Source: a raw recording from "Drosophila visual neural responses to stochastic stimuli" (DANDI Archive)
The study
The authors alter ion channel expression in single neuron types of the fly motion-detection circuit and ask how the timing of excitatory and inhibitory inputs relates to the speed tuning of motion detection. T4 (light edges) and T5 (dark edges) are direction-selective cells; Mi1 is an excitatory input to T4.

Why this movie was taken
It is one of many recordings, collected to compare manipulated flies with controls. By its label this living female is a genetic control: Mi1 driver, no manipulation. Two-photon imaging of the optic lobe; T4 and T5 express GCaMP6f (brighter when calcium rises). Left: fluorescence. Right: dF/F against each pixel's 25th percentile in this clip, so grey levels are relative. The session used visual stimuli including isolated bars, but what was shown here, and when, is not stored. The clip is an excerpt, raw frames 1-780 of 12762, 4 averaged per frame, 0 to 59.69 s at the stated 13 Hz (the series header says 3 Hz, taken as an error). Frames appear already motion-corrected; large shifts were moved back, leaving jumps and black margins. Stripes or uniform flicker are probably stray stimulus light. Scale not recorded; orientation may be rotated or mirrored.

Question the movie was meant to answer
Does calcium in T4 and T5 cells of a control fly change during a session with visual stimuli, and if so where and when?

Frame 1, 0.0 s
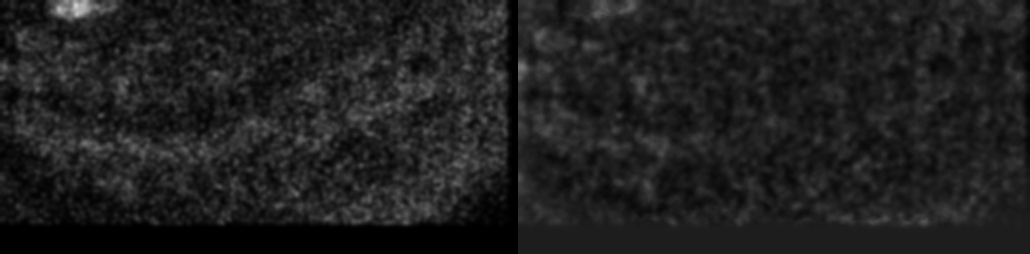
T4 and T5 neurons, the fly's first strongly direction-selective cells, are at or near resting calcium as the clip opens. GCaMP6f outlines their neuropil only faintly, as a curved, brighter band with a dimmer zone beside it, and dF/F is low and grainy almost everywhere, with no layer or column standing out. The band is probably a sheet of T4/T5 dendrites or axon terminals, but the frame cannot say which.

From other work, T4 dendrites in the innermost medulla layer compare excitation from Mi1 and Tm3 with differently timed inputs, including inhibition, from neighbouring columns, and so respond to light edges moving one way. T5 does the equivalent for dark edges in the lobula. Both send axons to four lobula plate layers, one per preferred direction. A moving bar should therefore raise calcium locally and briefly, in the columns and layers matched to its position and direction.

One compact structure at the tissue edge is much brighter than the rest, yet its dF/F is only slightly raised, so the brightness is mostly baseline: perhaps a cell body or neurite bundle rich in indicator. This Mi1-driver control has unaltered channels, so its responses should show the circuit's normal timing.

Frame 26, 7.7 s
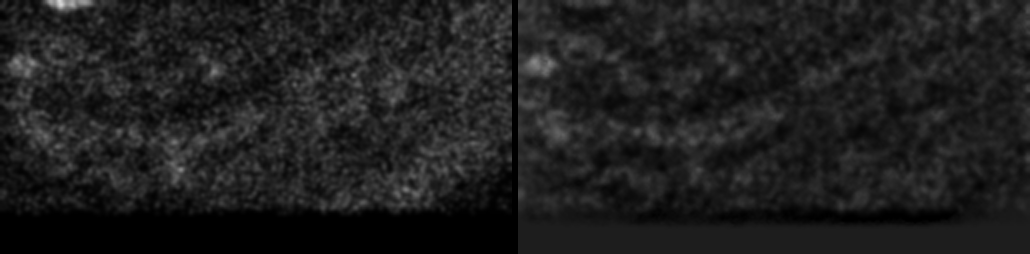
A small group of T4 or T5 neurites fired a brief calcium transient early in this interval and was back near baseline about a second later. At 1.2 s GCaMP6f and dF/F rose together along a short stretch of the curved band, strongest in two spots joined by a weaker bridge. By 2.5 s the rise was gone, while the rest of the band stayed near rest. Confinement to one stretch of one layer suggests that a few neighbouring columns were driven together or in quick succession, as a bar or edge crossing their receptive fields would do. With no stimulus record, spontaneous activity remains possible, and direction cannot be read.

By 7.7 s a different, smaller spot is active at the end of the tissue nearest the compact bright structure, probably neurites serving another part of the visual field. The band also looks slightly raised in dF/F, but the tissue has shifted, so this may be misalignment rather than calcium.

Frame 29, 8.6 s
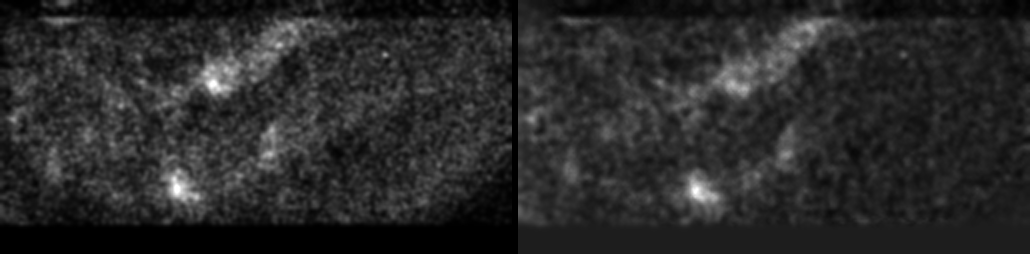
Two separate groups of T4/T5 neurites are now raising calcium together, with staggered onsets, the strongest and broadest activity so far. A compact cluster near the tissue edge leads: GCaMP6f is clearly up there by 8.0 s and keeps brightening. A long strip of a second layer follows, faint at 8.0 s, rising by 8.3 s and strong by 8.6 s, when a smaller patch joins along the same arc as the first cluster. The clusters hold their places while dF/F climbs and neighbouring neuropil stays low, so calcium entry explains this better than tissue movement.

The strip probably contains neurites from many neighbouring columns driven almost together, as by a long edge, while the cluster serves a narrower patch of visual space. The staggered onsets would fit an edge reaching different receptive fields in turn, but layer identity and direction remain unknown. The band's slight dF/F rise at 7.7 s vanished once the tissue realigned, supporting misalignment.

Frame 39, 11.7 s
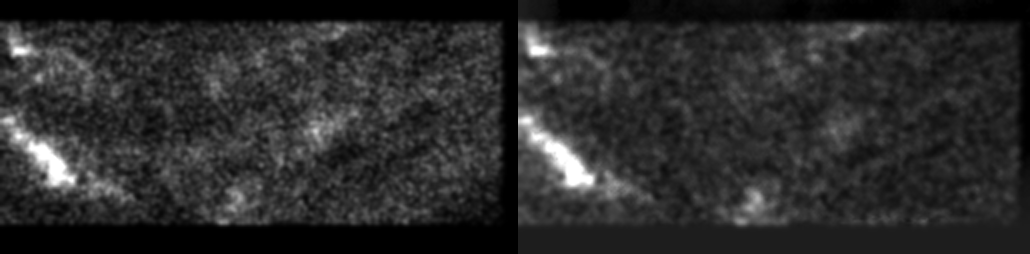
T4/T5 neurites are now being recruited in sequence along one layer, and then a new group responds far more strongly than any before it. On the arc, the cluster that led at 8.6 s fades by 9.2 s, while the strongest GCaMP6f signal passes to the next patch by about 9.5 s and to one farther along by 10.8 s, moving away from the end near the compact bright structure. The order strengthens the idea of an edge crossing neighbouring receptive fields, although weaker activity lingers behind the peak and direction in visual space stays unknown.

The second-layer strip stays active for about two seconds, brightest at its inner end, then falls sharply by 11.1 s. At 11.4 s neurites at the end nearest the compact structure light up in two places, and by 11.7 s they form a very bright strip with a compact spot near it; both were faint at 11.1 s. The arc patches hold their places, so tissue movement alone is an unlikely cause. These neurites probably serve another region of visual space, newly reached by a stimulus.

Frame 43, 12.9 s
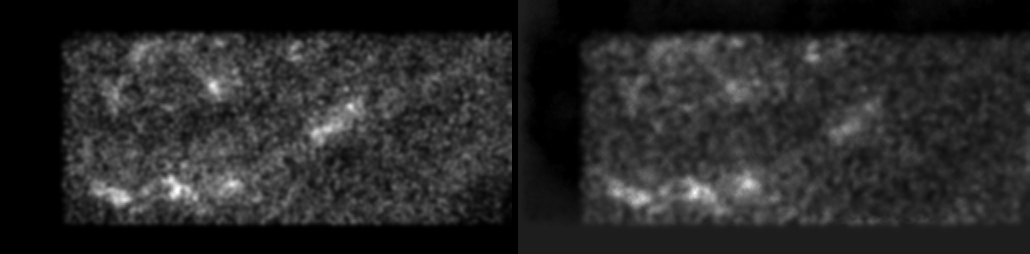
T4/T5 neurites are now passing a wave of calcium along their layers, the clearest sequential recruitment so far. The strip that was very bright at 11.7 s is weaker by 12.0 s, while GCaMP6f and dF/F rise in its neighbours farther into the tissue. The peak then reaches a compact patch beyond these at 12.6 s and another by 12.9 s, near an earlier arc patch. The second active row seems to advance the same way, though less cleanly.

Parallel progress through two rows is what an edge sweeping across a retinotopic map would produce, with each group firing as its receptive fields are crossed. The rows may be T4 and T5 layers, or dendrites and terminals. Weaker trailing signal probably includes GCaMP6f decay.

A short deeper segment keeps its place and stays mildly active, so tissue drift alone does not explain the wave. However, the strip's outer end has left view by 12.9 s, hiding its later decay.

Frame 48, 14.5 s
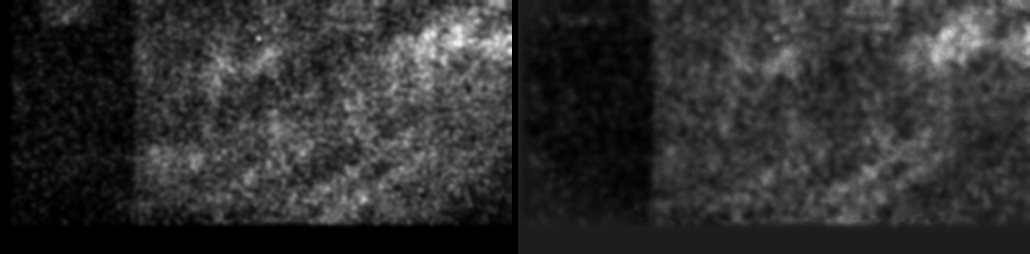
The calcium wave fades in the T4/T5 neurites it has already passed and probably carries on toward the far end, although brain movement confounds part of the reading. The row of patches active at 12.9 s weakens by 13.2 s and is mostly diffuse by 13.5 s, a decline over a few hundred milliseconds that would fit an edge having left those receptive fields, with GCaMP6f decaying behind it. The deeper segment lasts longer, shrinking by 13.8 s to little more than a spot at 14.2 s.

Meanwhile, thin parallel streaks, probably neurite bundles, appear across the deeper tissue at 13.8 to 14.2 s. Their arrival suggests that the focal plane slipped, so part of the apparent decay may be neurites leaving focus.

At 14.5 s a broad, bright cluster appears near the far end, at a site that was in view and weak at 14.2 s. It lies ahead of the wave and lights up about when the earlier pace would have brought an edge there, so it is probably the next group of columns. A large tissue shift coincides with it, though, so movement could have added brighter neuropil; whether it decays in place should help decide. The background has also risen evenly, inside the tissue and beyond it, since about 8 s. That fits stray light from a brightening screen, so the general brightening is not calcium.

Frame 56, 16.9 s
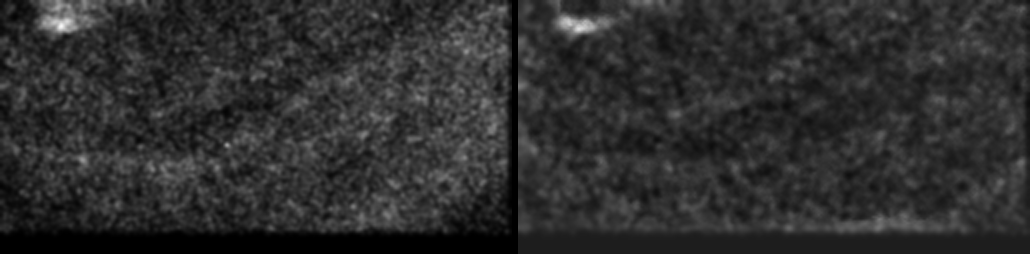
The T4/T5 neurites in the cluster that appeared at 14.5 s probably did fire. Their GCaMP6f signal peaks at 14.8 s, when the cluster resolves into several bright spots, and is much weaker by 15.4 s. It lingers faintly in the same stretch of the band through 16.0 s, and by 16.6 s only resting neuropil remains. A fade in place over one to two seconds fits a group of neighbouring columns driven briefly, followed by calcium clearance and indicator decay. This favours a real transient over the movement explanation left open at 14.5 s. The steepest drop may still be partly a focus change, because the deeper parallel neurites, sharp at 14.8 s, vanish over the same step.

The compact structure at the tissue edge is back in view and stays bright to 16.9 s. Its dF/F now pairs a bright rim with a dark one, which suggests displacement rather than calcium entry. Elsewhere T4/T5 are near rest, with no new group recruited.

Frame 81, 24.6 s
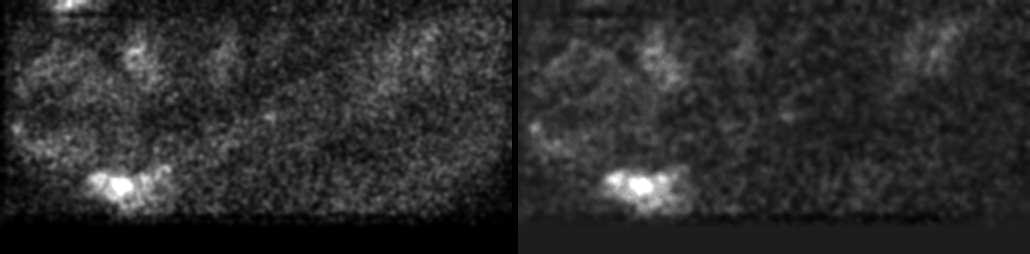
T4/T5 neurites stay near rest for over six seconds, then a second calcium wave enters from the end near the compact structure. From 16.9 to 23.1 s no group stands out clearly in GCaMP6f or dF/F, so the activity is episodic, as expected if no effective edge crosses these receptive fields in the gaps.

At 23.4 s two small spots light up at the outermost end, and by 23.7 s they form a short, bright strip. At 24.0 s the signal spreads along the layer while a ring-like group in the second row joins. By 24.3 s a compact cluster farther along is the brightest, peaking at 24.3 to 24.6 s as the strip behind it fades; by then the second row has reached a patch farther along too, and a faint patch shows near the far end. This is the same direction, and nearly the same lower-row sites, as the wave at 11.7 to 12.9 s. An edge crossing neighbouring columns would explain the order, and its repetition makes spontaneous firing less likely.

The tissue shifts by 24.6 s, but the cluster's site was in view and quiet at 23.7 s, so calcium entry is the likelier cause.

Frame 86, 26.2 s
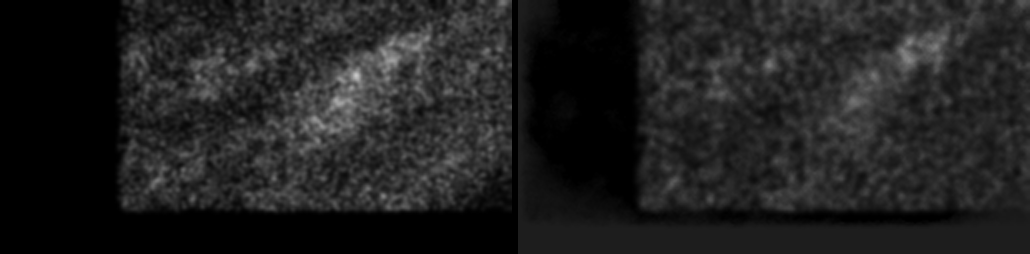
The second calcium wave moves on along both T4/T5 rows, away from the compact structure, while the neurites behind it recover. The cluster near the tissue edge declines almost in place from 24.6 s and contracts to a small remnant by 25.8 s, about a tenth of its peak rise, as expected from calcium clearance and indicator decay. This favours calcium over a focus change. By 26.2 s the site is out of view, so its last decay is hidden.

In the second row, the peak passes from the patch active at 24.6 s to a compact one farther along, which brightens sharply at 25.2 s, has about half that rise at 25.5 s and a quarter at 25.8 s. Such a brief, local response suggests that a few columns were crossed quickly. Toward the far end, a weak patch persists throughout, and by 25.8 to 26.2 s activity appears along an oblique strip there, where an edge continuing the same way would arrive. The dF/F rise is modest and coincides with a large brain shift, however, so some of the strip may be resting neuropil brought into focus.

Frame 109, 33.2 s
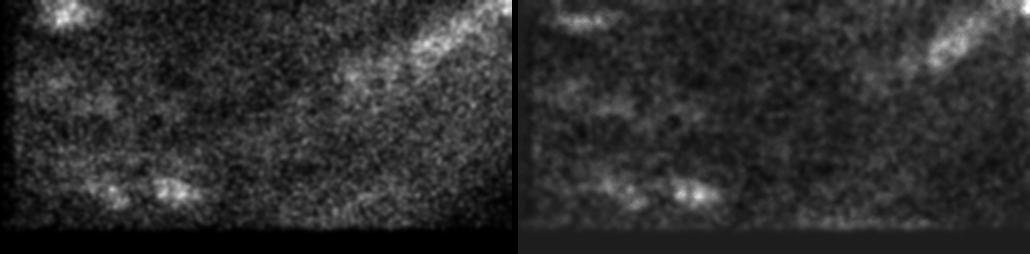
T4/T5 neurites return to rest for several seconds, and then a burst starts at the far end of the tissue, opposite to where the waves near 12 and 24 s began. From 27.4 to 30.8 s no group stands out, and the oblique strip seen at 26.2 s is already gone at 27.4 s. The even background that rose from 8 s has also dropped back by about 28 s, which fits a screen going dark, so a dark edge acting through T5 may have driven the burst that just ended.

At 32.0 s a faint spot appears beyond the curved band. At 32.6 s neurites in the far corner brighten, by 32.9 s they form a strong strip, and by 33.2 s its activity reaches farther in. By then GCaMP6f and dF/F are also strong in a compact cluster at about the site of the 32.0 s spot, with a weaker cluster beside it and fainter patches in the second row.

The tissue is nearly aligned from 30.8 to 33.2 s, so calcium entry is the likelier cause. Since the near clusters follow the far strip by only a few tenths of a second, more than one edge or layer is probably involved.

The compact edge structure stays bright throughout with variable, rim-like dF/F, consistent with high baseline indicator plus movement.

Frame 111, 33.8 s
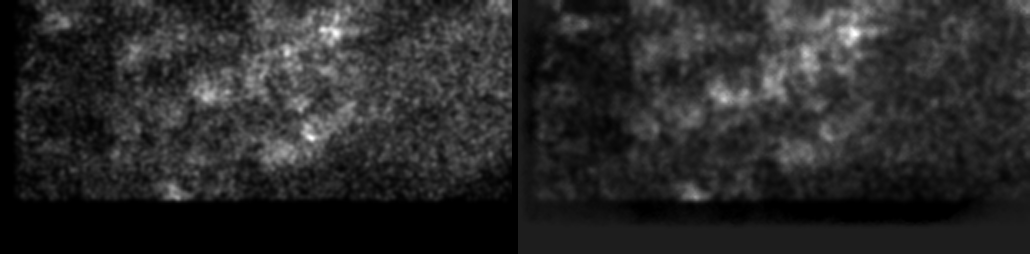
T4/T5 activity appears to pass from the strip at the far end into deeper tissue, toward the compact structure and so opposite in direction to the waves near 12 and 24 s, but a brain movement makes this recruitment uncertain. By 33.5 s the strip has almost gone and a broad patch farther in is brighter. By 33.8 s GCaMP6f and dF/F show two roughly parallel oblique rows of patches, where dF/F was near rest at 33.2 s. An edge crossing the retinotopic map the other way could drive two layers like this, with each patch a few neighbouring columns.

However, the strip's near-complete loss in about 0.3 s is fast for calcium clearance plus indicator decay, and the normally bright edge structure dims at 33.8 s, so the focal plane has probably slipped. Some of the rows may be resting neuropil newly in focus; fading in place would favour calcium.

The T4/T5 cluster near the tissue edge contracts to a brighter spot at 33.5 s, supporting continued calcium entry there. At 33.8 s it is partly cut off, so its weakening cannot be read as decay.

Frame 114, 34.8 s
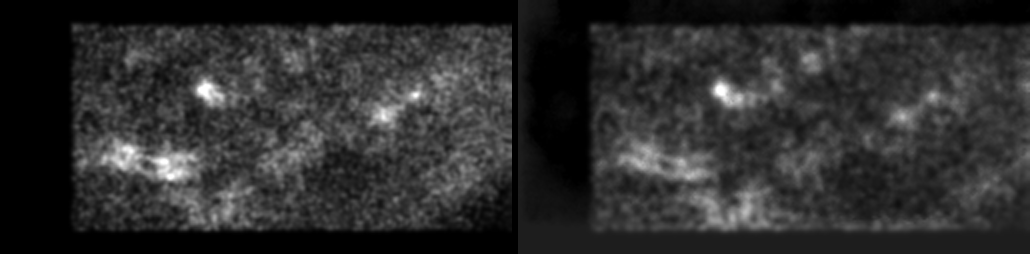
T4/T5 activity travels from the far end along the upper oblique row and ends in one intense group, the reverse of the route taken near 12 and 24 s. By 34.2 s GCaMP6f and dF/F jump in a compact patch at the row's inner end, while the neurites behind it weaken over the next 0.6 s. The patch stays bright at 34.5 s and has partly faded by 34.8 s. Because the row fades roughly in place with the patch firing at its end, calcium now seems a better explanation than the focus slip raised at 33.8 s, at least for this row. An edge crossing successive columns in the opposite direction would produce this order.

In the other row, the earlier patches dim and two spots farther outward brighten by 34.8 s, so not every group follows one direction.

Near the tissue edge, signal spreads from the old cluster into a neighbouring stretch, forming a long strip. This is less certain: it coincides with a large brain shift and its dF/F is modest, so bright resting neurites may contribute.

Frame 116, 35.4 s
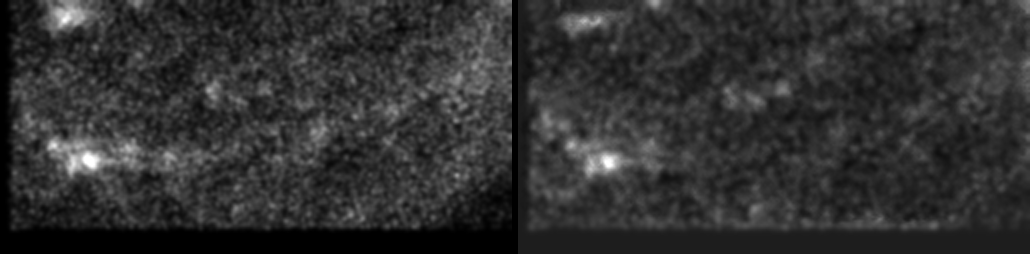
T4/T5 activity near the tissue edge shifts outward along its strip while most other groups decay. By 35.1 s GCaMP6f and dF/F rise strongly in a compact spot at the strip's outer end, a site in view but weak at 34.8 s. By 35.4 s the strip's inner stretch has dimmed, the spot is still bright, and a smaller one has appeared farther out. High dF/F and this uneven change favour calcium over the resting neurites suspected at 34.8 s, at least at the outer end. An edge reaching successive columns would explain the order, although its direction in visual space remains unknown.

The intense group deeper in the tissue fades in place to a faint remnant by 35.4 s, strengthening the calcium reading of that row. The two spots in the other row nearly vanish by 35.1 s, a drop fast enough that a focus change may contribute, since the brain has shifted and the compact edge structure is back in view.

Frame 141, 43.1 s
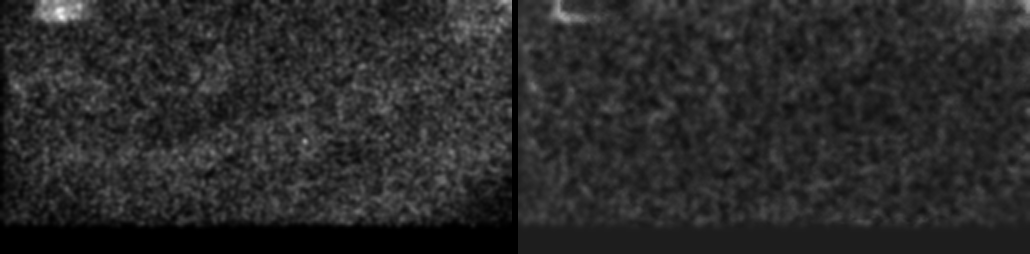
The T4/T5 wave runs out at the end of the tissue near the compact structure, and the neurites then rest for about five seconds or more, the third such pause after a burst of activity. At 35.7 s the spot that was strong at 35.4 s is already weaker, while GCaMP6f and dF/F rise in a short strip at the outermost end of the layer, strongest at 36.0 s and faint by 36.6 s. An edge leaving the last columns in view would do this, and the fading fits calcium clearance plus GCaMP6f decay, supporting a real response at 35.4 s. By 37.8 s even the weak remnant along the curved band has vanished.

From 37.8 to 41.8 s no group stands out while the resting band remains visible, so lost focus alone does not explain the silence. Probably no effective edge crosses these receptive fields.

By 43.1 s GCaMP6f and dF/F are slightly raised in a diffuse patch at the far end, near where earlier strips appeared. This could be a new response starting, but it is weak and movement remains possible. The compact edge structure keeps its bright baseline and rim-like dF/F, consistent with displacement.

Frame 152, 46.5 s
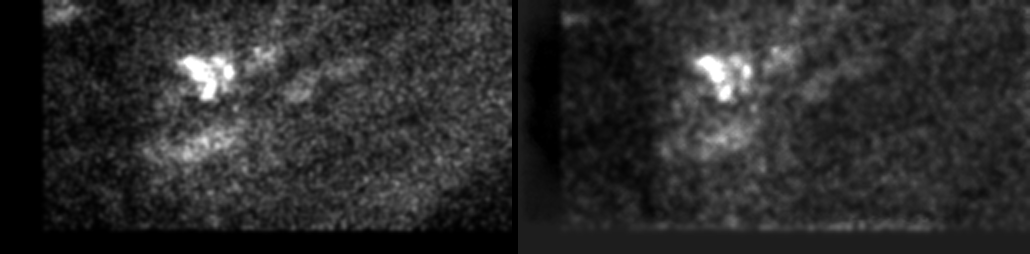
T4/T5 neurites pass calcium inward from the far end of the tissue, ending in an intense response in a compact group, much like the episode near 33 to 34 s and opposite to those near 12 and 24 s. The diffuse far-end patch at 43.1 s does not build steadily: it flares at 44.0 s and dips at 44.6 s. By 44.9 s GCaMP6f and dF/F rise there along a strip reaching inward, by 45.2 s the signal breaks into separate patches somewhat deeper, and by 45.8 s only a faint patch remains farther in, with little dF/F. At 46.5 s several closely spaced spots are very bright, above a weaker parallel row.

An edge crossing neighbouring columns, driving two layers together, would explain this order, and its repetition makes a repeated stimulus likelier than chance spontaneous firing. The final step coincides with a large brain shift, and the compact edge structure dims. Still, the group's site was in view at 46.2 s and near rest, and no resting neuropil seen so far matches its brightness 0.3 s later, so calcium entry is likelier; the weaker row could be partly a focus change.

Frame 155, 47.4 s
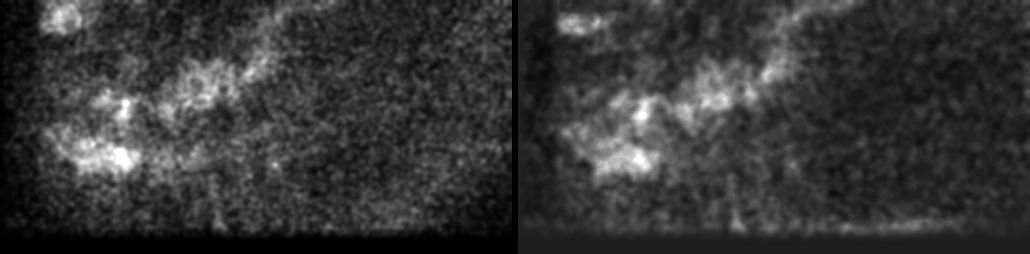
T4/T5 neurites now carry the calcium wave onward along both rows, away from the far end where this episode began. The intense group in the upper row still glows at 46.8 s, when GCaMP6f and dF/F also rise in the stretch just ahead of it. It fades almost in place to a diffuse patch by 47.4 s, as a new compact spot brightens farther ahead. The parallel row strengthens sharply at 46.8 s, and its peak moves the same way at 47.1 and 47.4 s. This makes calcium likelier than the focus change suspected for that row at 46.5 s.

Two rows advancing together, each site lasting under about a second, fit one edge crossing neighbouring columns represented in two layers, with indicator decay trailing behind.

By 47.4 s a thin band behind the upper row also looks raised. The compact edge structure sharpens at the same time, so this may be resting neuropil returning to focus rather than a new response.

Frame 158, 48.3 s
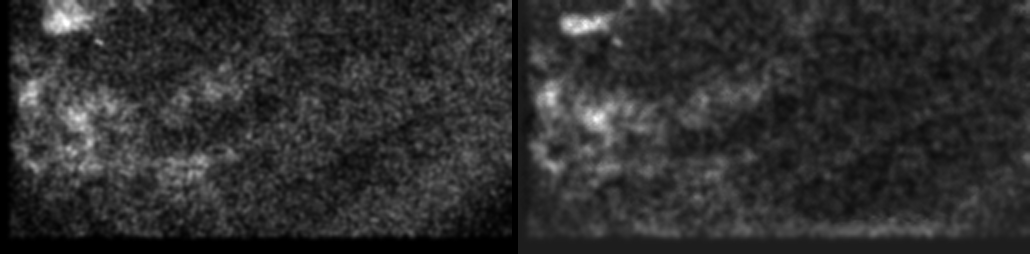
The T4/T5 calcium wave reaches the end of the tissue near the compact edge structure and is now breaking up. In the lower, parallel row, the GCaMP6f and dF/F peak moves outward again at 47.7 s, then falls to small spots by 48.0 s and to a weak band by 48.3 s. This row lies along the resting curved band, as the one at 35 s did, whereas the oppositely moving waves near 12 and 24 s ran just outside it; neurites of different T4/T5 layers may therefore be carrying the two directions. In the upper row, the stretch behind the front fades largely in place over the same second, as expected from calcium clearance plus indicator decay after an edge has passed.

A small group at the outer end strengthens by 48.0 s and stays active at 48.3 s, while a patch just behind it brightens again. These may be the last columns crossed, but tissue was entering view there, so their true onset is hidden.

The thin band behind the upper row fades while the compact structure stays sharp, which weakens the earlier idea that refocusing alone made it appear. Fine streaks running across the rows also come and go around 47.7 s; they could be fibres carrying calcium to or from the active neurites, or fibres passing through focus.

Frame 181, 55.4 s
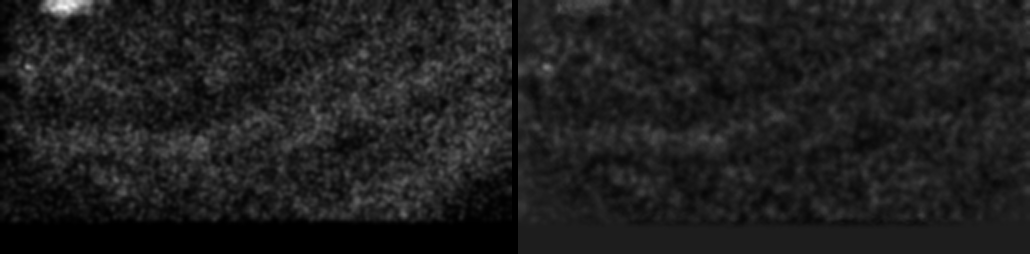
T4/T5 neurites fall back to rest after the wave, broken only by one brief, isolated response toward the far end of the tissue. By 49.5 s the patches in the upper row have lost nearly all their extra GCaMP6f signal, but the stretch of curved band behind the wave stays weakly raised until about 50.2 s and is near rest by 50.8 s. Such a decline fits calcium clearance plus indicator decay, perhaps with some lasting weak drive. The even background falls over the same seconds, as it did after the burst near 24 s, which fits the screen darkening again; a dark edge acting through T5 is therefore a plausible cause of this wave.

At 51.1 s a short oblique strip of neurites lights up, peaks at 51.4 s with high dF/F and shrinks to its outer end by 52.0 s. It was near rest at 50.8 s and is nearly so again by 52.9 s. The surrounding tissue stays roughly in place, so calcium entry is likelier than movement. No second row or travelling wave accompanies it, unlike the earlier bursts. A small stimulus crossing a few columns, or spontaneous firing, could explain it.

From 53.2 to 55.4 s no group stands out, while the resting band remains visible, so the silence is not simply lost focus.

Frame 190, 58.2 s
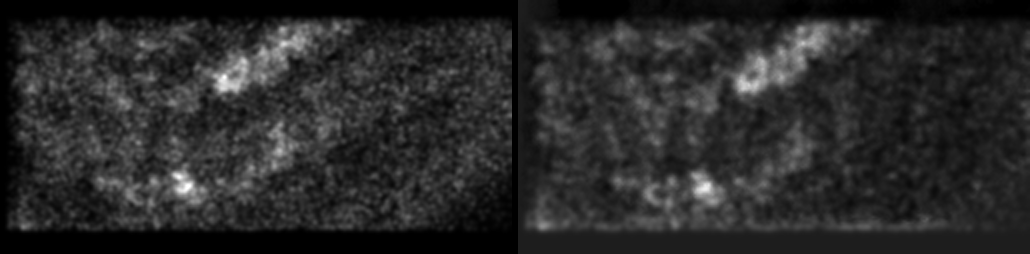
T4/T5 neurites stay at rest for another second or so, then repeat the burst that opened at 8.0 s, in the same groups and nearly the same order. No group stands out from 55.4 to 56.3 s, there are only faint hints at 56.6 s, and a spot in the lower row is visible by 56.9 s. By 57.2 s GCaMP6f and dF/F rise in patches along both rows, including one near the compact edge structure, where a spot also preceded the earlier burst. In the upper row, a diffuse patch grows into a strong oblique strip by 57.8 s and is brighter still, and clumped, at 58.2 s. In the lower row one spot persists, and a patch farther along joins by 57.8 s, while the patch near the edge structure fades.

The brain shifts and the edge structure leaves view, yet the upper patch and lower spot keep their relative places, and the pattern matches that of about 49 s earlier closely. Calcium entry is therefore the likelier main cause, and chance spontaneous firing is very unlikely; the same stimulus has probably returned. The clumps may be neighbouring columns driven by one edge. The lower row's later recruitment runs toward the far end, as at 8.6 to 10.8 s and in the waves near 12 and 24 s, and opposite to those near 34 and 46 s.

